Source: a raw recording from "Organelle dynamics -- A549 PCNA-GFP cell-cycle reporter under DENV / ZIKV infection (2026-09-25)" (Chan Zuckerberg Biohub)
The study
Live A549 human lung adenocarcinoma cells, endogenously tagged with PCNA-GFP, were left uninfected (well C2) or infected with dengue (C3) or Zika virus (C4), both at MOI 5, and imaged in 3D on the mantis label-free and light-sheet microscope. Each condition has 33 fields; 70,000 cells were seeded per well.

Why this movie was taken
It is one field of the dengue well, from a collection made to follow organelles and cell-cycle state during infection; it was not chosen for what it shows. Left panel: PCNA-GFP fluorescence (white), a reporter of DNA replication foci in S phase. Right panel: label-free phase of the same field, one plane. No channel reports which cells are infected. 91 frames, 30 min apart, from 3 h to 48 h after infection, so virus was added before filming began; 0.227 µm per pixel. Fluorescence is a projection that may not span the cells' whole depth, reduced in size and shown with gamma 0.55 and fixed contrast; the brightest parts can saturate. Bleaching, drift and focus are uncorrected. Fields of one well can overlap, so they are not independent replicates.

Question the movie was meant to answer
How do PCNA-GFP signal, cell division, and cell shape and number behave over time in a dengue-exposed culture, and do they differ from the uninfected and Zika wells?

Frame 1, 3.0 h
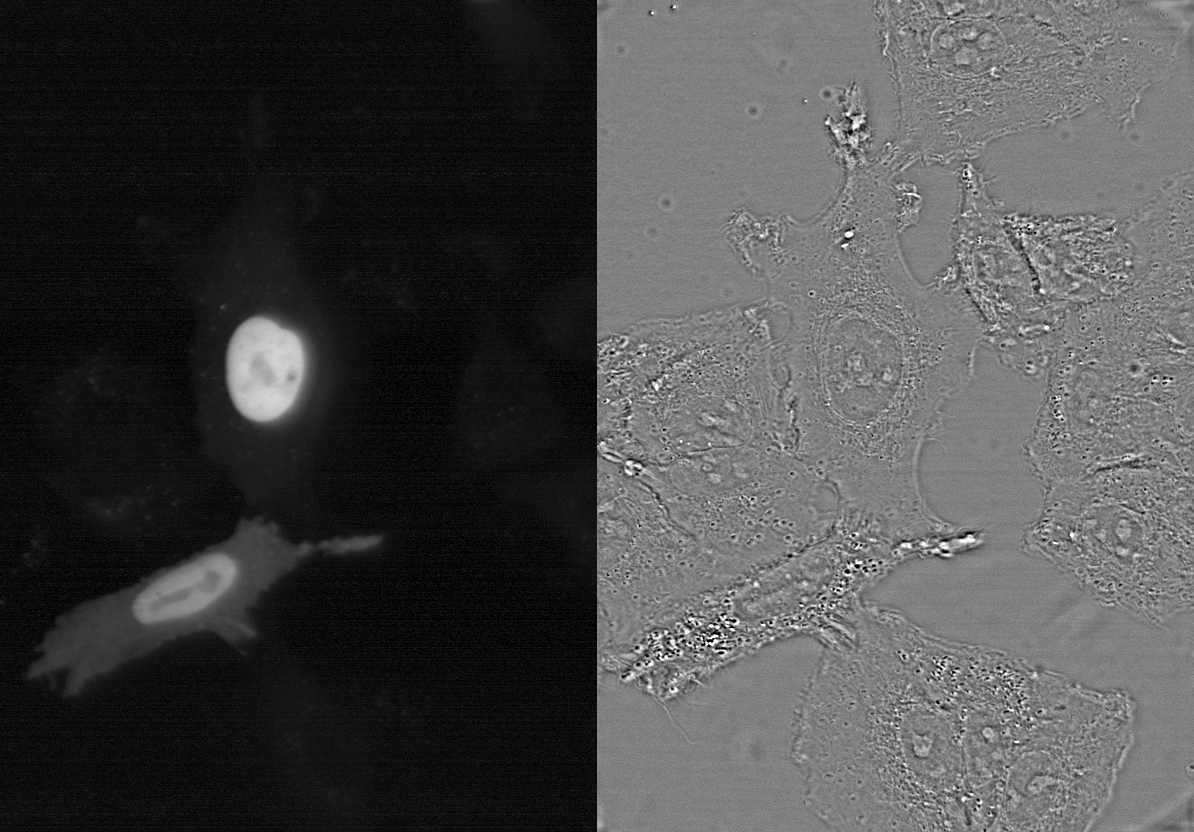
These A549 cells are lung-derived epithelial cells growing as a sparse, flat sheet with open gaps, and they entered filming about 3 h after dengue virus was added. PCNA is the sliding clamp that tethers DNA polymerase to its template. It is diffuse in the nucleus in G1 and G2 and gathers into foci at replication sites in S phase, so PCNA-GFP can report cell-cycle position. Dengue is an RNA virus that, in other work, copies its genome on remodelled ER membranes. It does not need the host replication fork, so any change in PCNA or division would be an indirect effect.

Only two of roughly ten cells carry clear PCNA-GFP, probably because the tagged population is mixed; the rest can be judged only by phase. The central cell concentrates PCNA in a smooth nucleus that excludes the nucleoli, without distinct foci, which fits G1 or G2, although fine early-S foci could be blurred by projection. The elongated cell below it, packed with granules or droplets, holds PCNA in its cytoplasm as well as its nucleus, for reasons one frame cannot settle.

Most cells are well spread with intact nuclei and nucleoli, and none is clearly rounded for mitosis. Nothing yet shows viral damage, as expected this early, nor which cells are infected.

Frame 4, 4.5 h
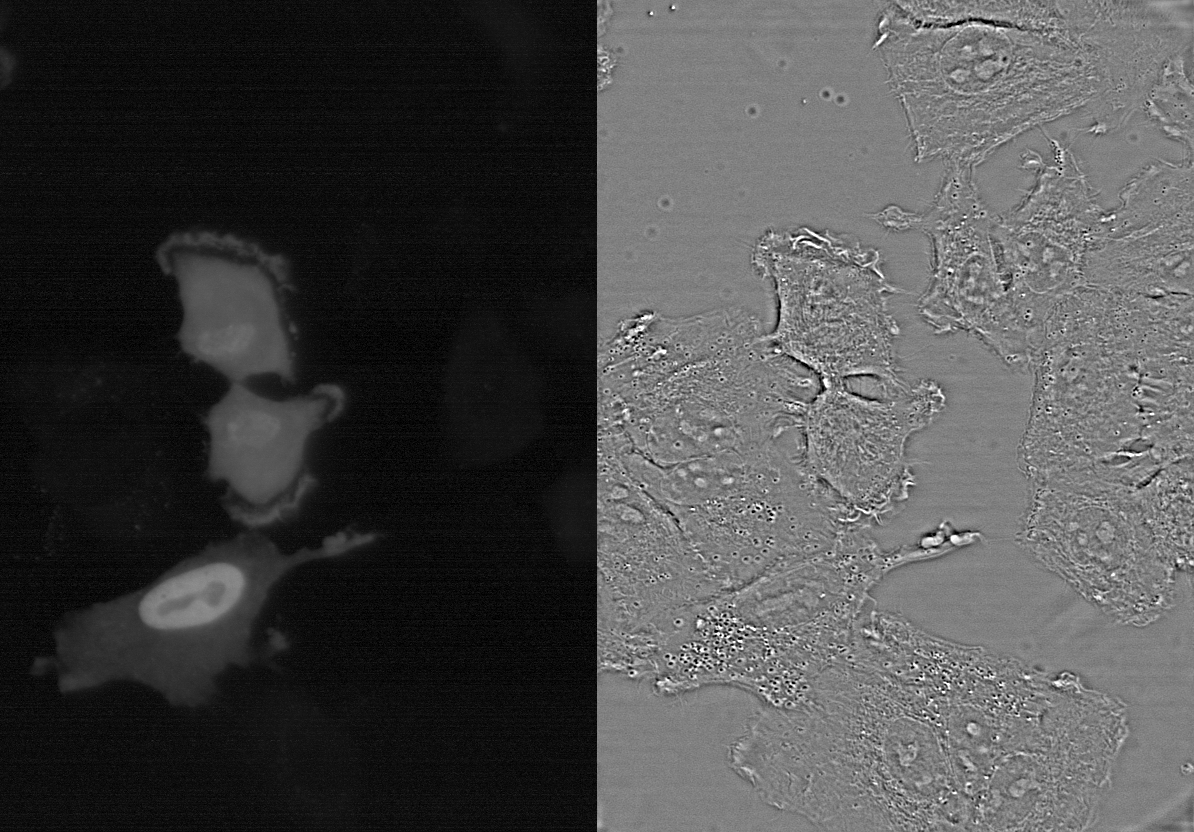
The central cell has gone through mitosis and split in two within about an hour, which settles the earlier G1-or-G2 question: it was in G2. It was still flat with an intact, PCNA-filled nucleus at 3.5 h. By 4.0 h it had rounded up on radiating retraction fibres, and PCNA filled the whole cell except for a faint central band, probably the metaphase plate. PCNA spread out because the nuclear envelope broke down, so the dimmer signal mainly reflects dilution rather than loss.

By 4.5 h two daughters lie on either side of the former plate, still joined by a narrow bridge. They ruffle and respread away from each other, and each is only beginning to concentrate PCNA in its small new nucleus, probably by renewed nuclear import.

A cell at the field's edge was also rounded at 4.0 h, perhaps another mitosis. The granular cell spread wider without PCNA foci. Division therefore proceeds in this dengue-exposed culture, though whether the dividing cell was infected is unknown.

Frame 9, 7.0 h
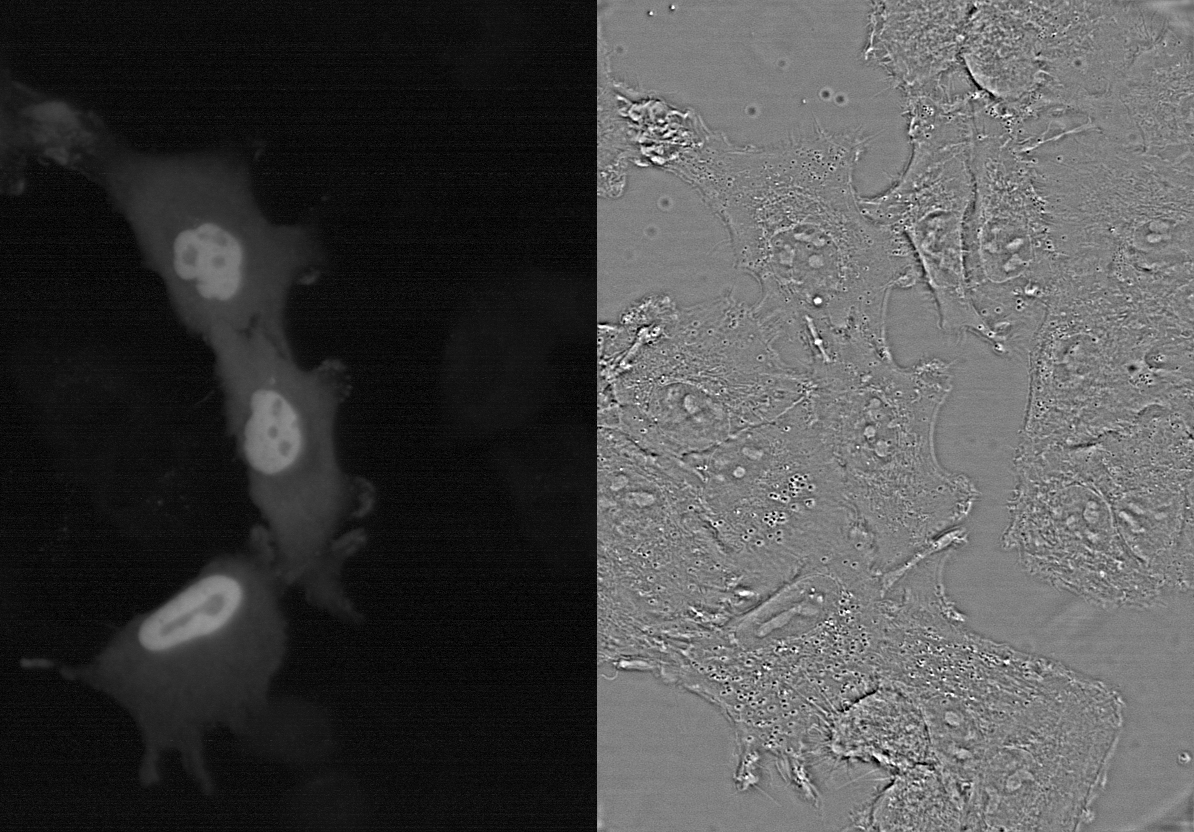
The two daughters have exited mitosis and rebuilt their nuclei, and are now probably in early G1. Nuclear import was fast: PCNA was barely enriched in their nuclei at 4.5 h but clearly concentrated there by 5.0 h. The nuclei then enlarged more gradually, and several small PCNA-poor gaps became fewer, larger ones that match the nucleoli in phase, probably as nucleoli reassembled and fused. PCNA shows no clear S-phase foci. Both daughters flattened behind ruffling protrusions; the upper one extended away from its sister while the pair stayed in contact, so final abscission cannot be judged.

Two PCNA-dim neighbours, one at the upper edge and one beside the granular cell, rounded on retraction fibres at 6.5 h and appear as paired daughters by 7.0 h. Division therefore continues here, though infection status remains unknown. The granular cell partly retracted, leaving thin processes, but its nuclear PCNA stayed diffuse, with no sign of S-phase entry.

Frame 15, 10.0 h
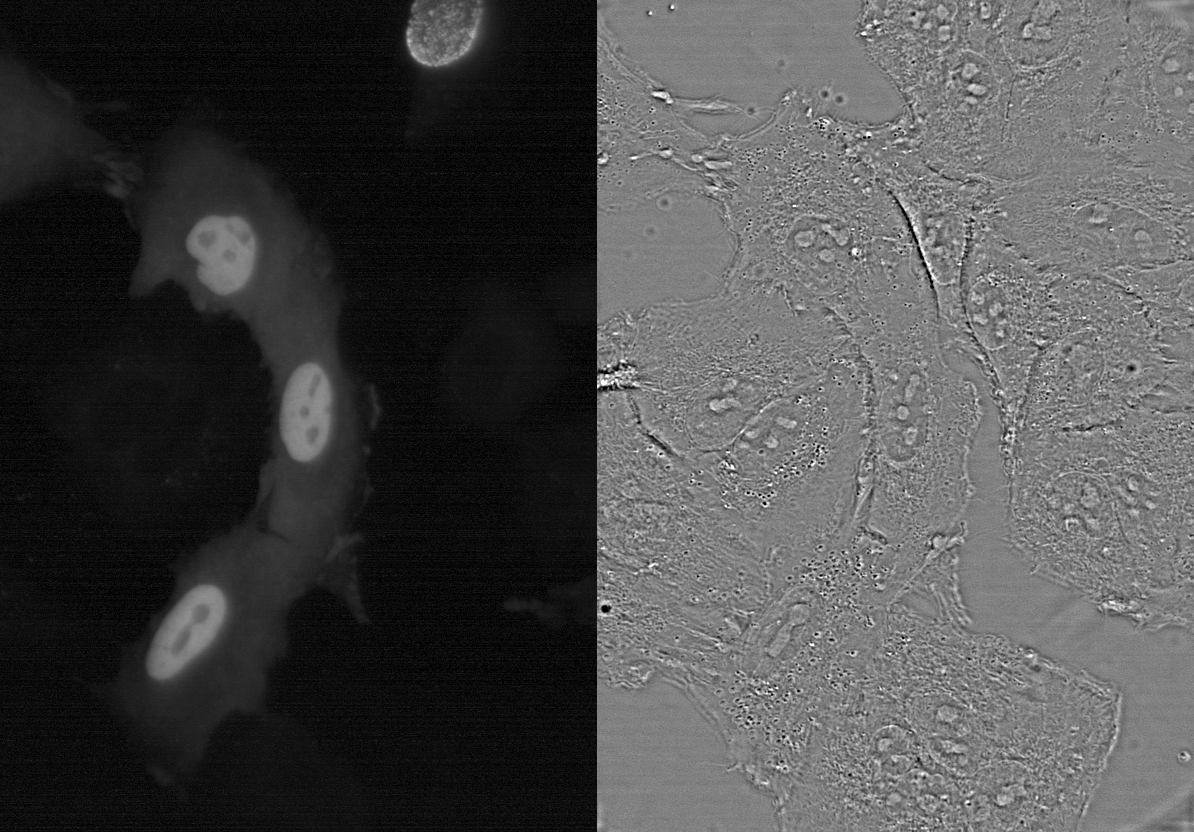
A cell replicating its DNA has crawled into the field, giving the first clear S-phase nucleus here. Its edge reached the upper border at 8.5 h, and by 10.0 h the exposed nucleus shows PCNA gathered into many bright foci, in its interior and along its rim. That is where clamps are loaded at active forks, and the pattern suggests mid S, although part of the nucleus is out of view. DNA synthesis therefore continues in at least one dengue-exposed cell of unknown infection status.

Because foci resolve in this cell, the smooth nuclei of the two daughters and the granular cell are more convincingly outside S. About 5.5 h after division, the daughters still fit G1. The lower one narrowed and its nucleus lengthened, probably shaped by spreading neighbours and cytoskeletal tension, while the granular cell withdrew its thin processes.

The PCNA-dim pairs that divided near 7 h have flattened again. No cell shows clear viral damage.

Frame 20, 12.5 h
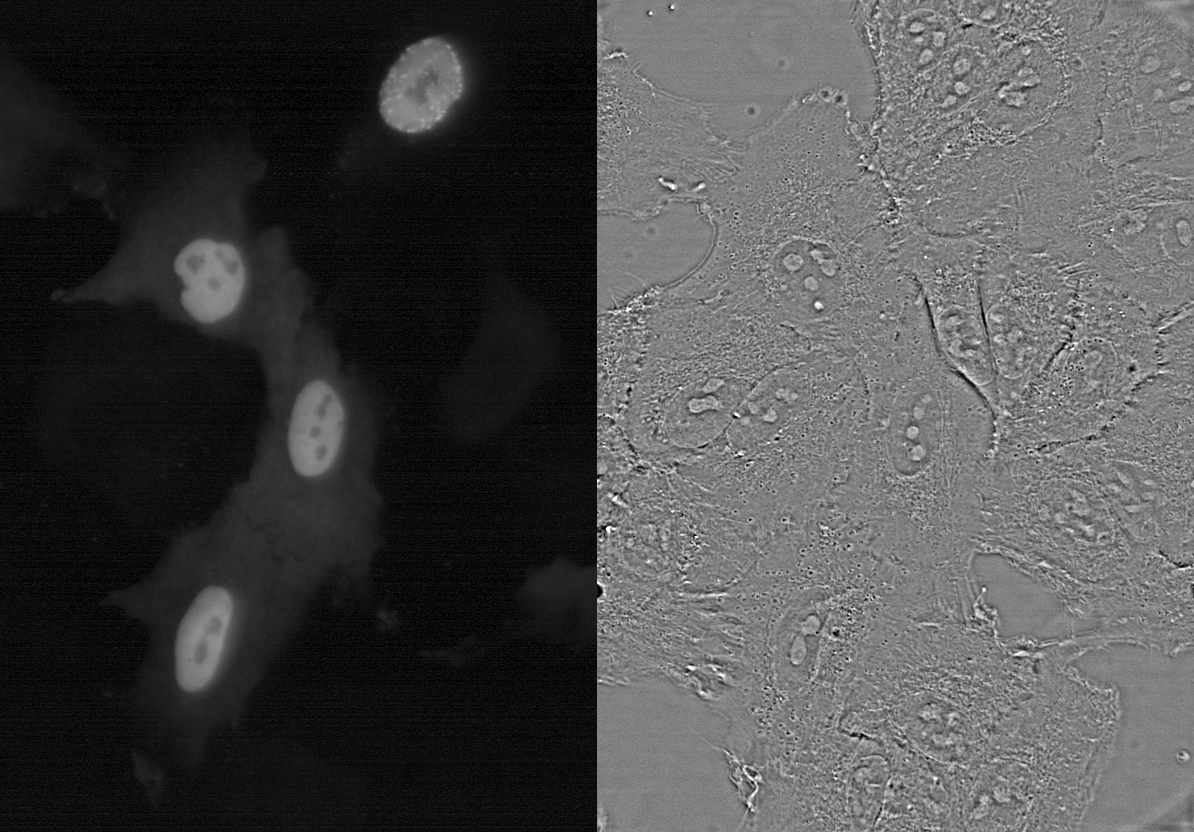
The replicating cell is well advanced in S phase, probably passing from mid toward late S, now that its whole nucleus has moved into view. Its many fine PCNA foci became coarser and brighter by 11.0-11.5 h, as expected when clusters of replicons in denser chromatin take over from scattered early origins. At 12.0 h the foci abruptly lose contrast against a smoother nucleoplasm, and at 12.5 h those that remain lie mainly along the nuclear rim, where late-replicating heterochromatin lies in other cells. Clamp unloading could contribute, but it would only redistribute PCNA, whereas this nucleus also lost about 12% of its total signal in one step at 12.0 h while its neighbours' nuclei held steady. It probably shifted partly out of the imaged depth, so the fading cannot yet be read as forks finishing. DNA synthesis continues in this cell, whose infection status is unknown.

The two daughters, about 8 h after division, and the granular cell still hold smooth nuclear PCNA, so none has visibly entered S. The upper daughter extended a tapering process, while the lower one spread sideways and, with its neighbours, closed much of the gap beside it. The sheet is thus becoming more continuous, without clear viral damage.

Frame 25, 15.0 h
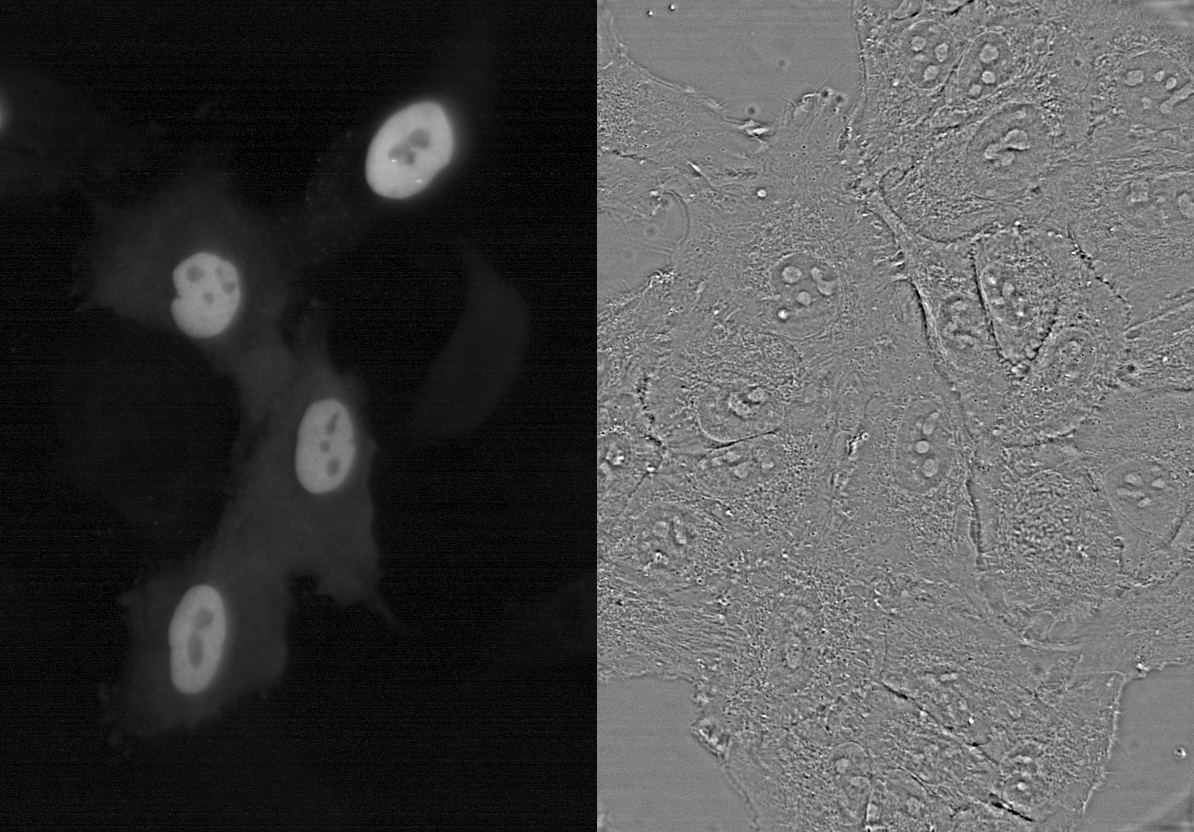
The replicating cell has finished nearly all its DNA synthesis and is passing from late S into G2. Its PCNA foci were bright, coarse and well separated over a smooth pool at 13.0 h, sparser and mostly along the rim at 13.5 h, then nearly gone by 14.0 h. At 15.0 h only a few specks remain, near the nucleoli and lower rim, probably the last replicating heterochromatin. The sharp return of foci at 13.0 h came with a one-step rise of about a quarter in the nucleus's total PCNA, which supports an imaging dip at 12.0-12.5 h rather than a pause in replication. Clamp release explains the smoother pattern, but not the further rise in total nuclear PCNA, about 30% from 13.0 to 15.0 h; continued PCNA accumulation or more of the nucleus entering the imaged depth could.

A PCNA-dim cell near the lower border rounded on long retraction fibres at 13.5 h, appeared as two daughters by 14.0 h and reflattened, while spreading cells closed the nearby gap. Another neighbour's nucleus now looks granular without clear nucleoli, possibly prophase. The earlier daughters, about 10.5 h old, and the granular cell still lack S-phase foci.

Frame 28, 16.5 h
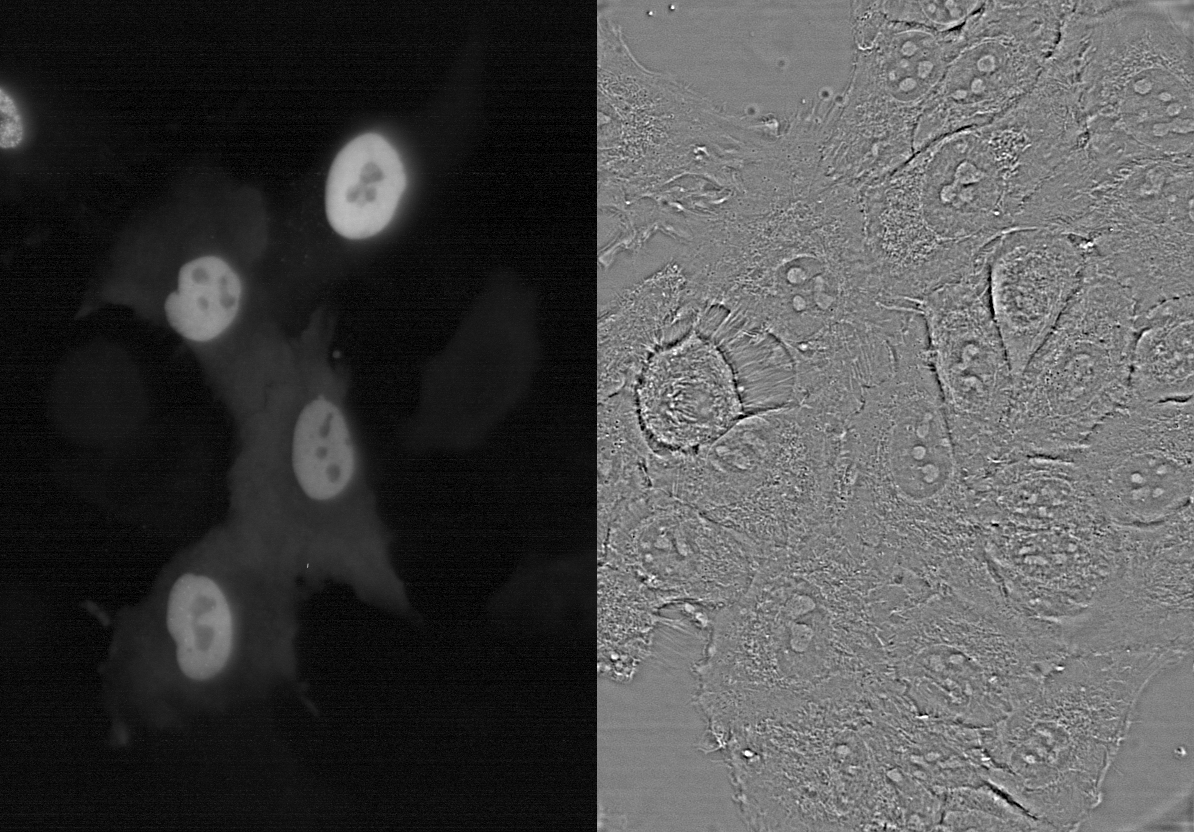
Cells in this culture are dividing at several sites, and the suspected prophase cell has confirmed that reading. By 15.5 h it had become two rounded daughters, which by 16.5 h have reflattened and show nuclei with several small nucleoli. A PCNA-dim neighbour kept its nucleoli at 15.5 h, lost them behind a granular texture by 16.0 h, and by 16.5 h has rounded on retraction fibres, as chromosome condensation and then adhesion remodelling would produce. A teardrop-shaped cell has also lost clear nucleoli, perhaps in prophase.

The former S-phase cell now fits G2: its last focus was at the nuclear rim at 15.5 h, and from 16.0 h PCNA is smooth. At the opposite edge, another PCNA-positive nucleus is entering view with many foci, so it is replicating DNA.

The two daughters, about 12 h old, and the granular cell still show no foci. The lower daughter has probably suffered a brief rupture of her nuclear envelope. A small PCNA-positive bud stood at the tip of her nucleus at 16.0 h; by 16.5 h it had nearly flattened, nuclear PCNA had fallen by about a sixth, and PCNA in her cytoplasm had risen by about a fifth, while her sister's nucleus did not change. Cytoskeletal compression at a weak patch of lamina causes such interphase ruptures in other cells [PMC8657813]. Infection status remains unknown.

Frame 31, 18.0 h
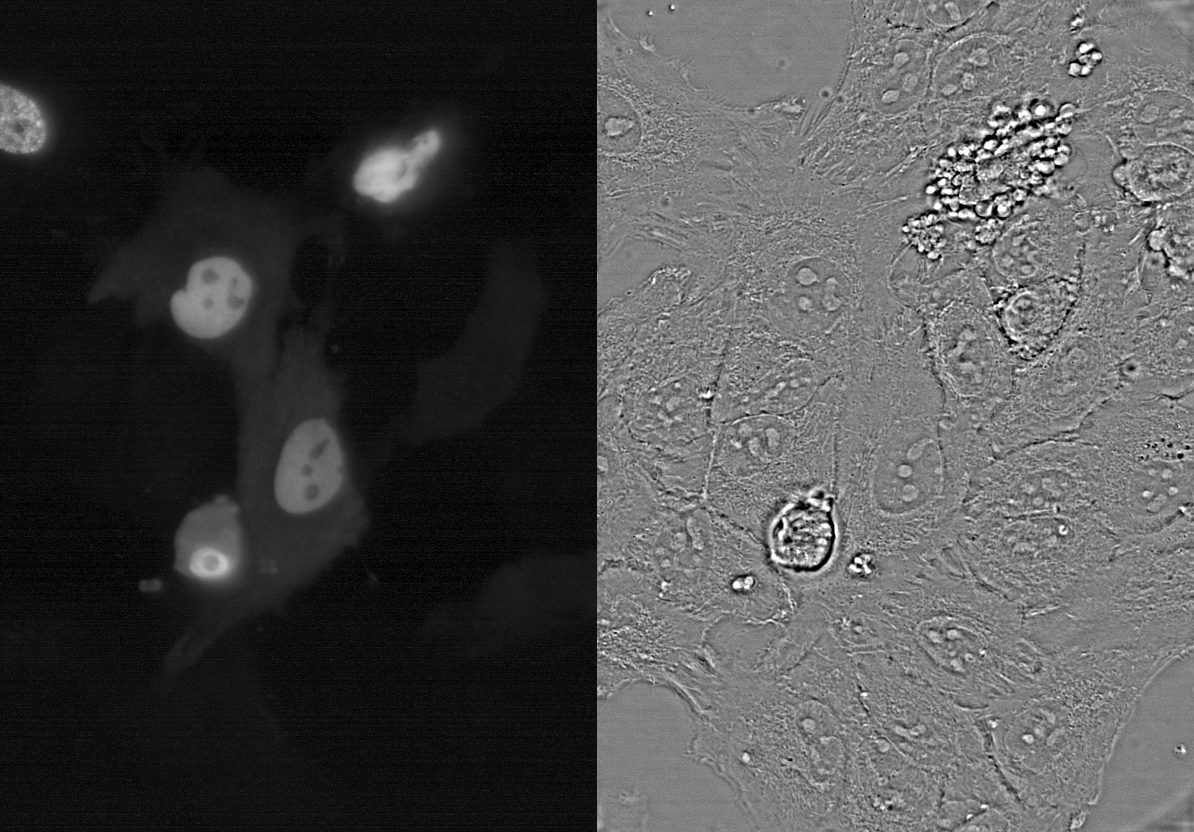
Two PCNA-positive cells collapse in a way that fits apoptosis, the first clear deaths here. The granular cell was flat at 16.5 h; by 17.0 h it had contracted and blebbed, with PCNA still packed into a small, bright nucleus. Mitotic envelope breakdown had instead spread PCNA through the whole cell. By 17.5 h several bright pieces and blebs surround it, and at 18.0 h a shrunken body holds a PCNA ring, probably around condensed chromatin. The G2 cell stayed flat with a smooth nucleus until 17.5 h, then by 18.0 h shrank into a mass of blebs around a distorted nucleus. Caspase-driven actomyosin contraction probably produces this speed. Dengue could be the trigger, but so could light damage or spontaneous death; the uninfected well must decide.

Division continues alongside: the PCNA-dim cell rounded at 16.5 h has reflattened as two daughters, and the teardrop cell rounded by 17.0 h and split by 17.5 h, confirming prophase. The lower PCNA-positive daughter spreads into vacated space, while the edge cell still replicates DNA.

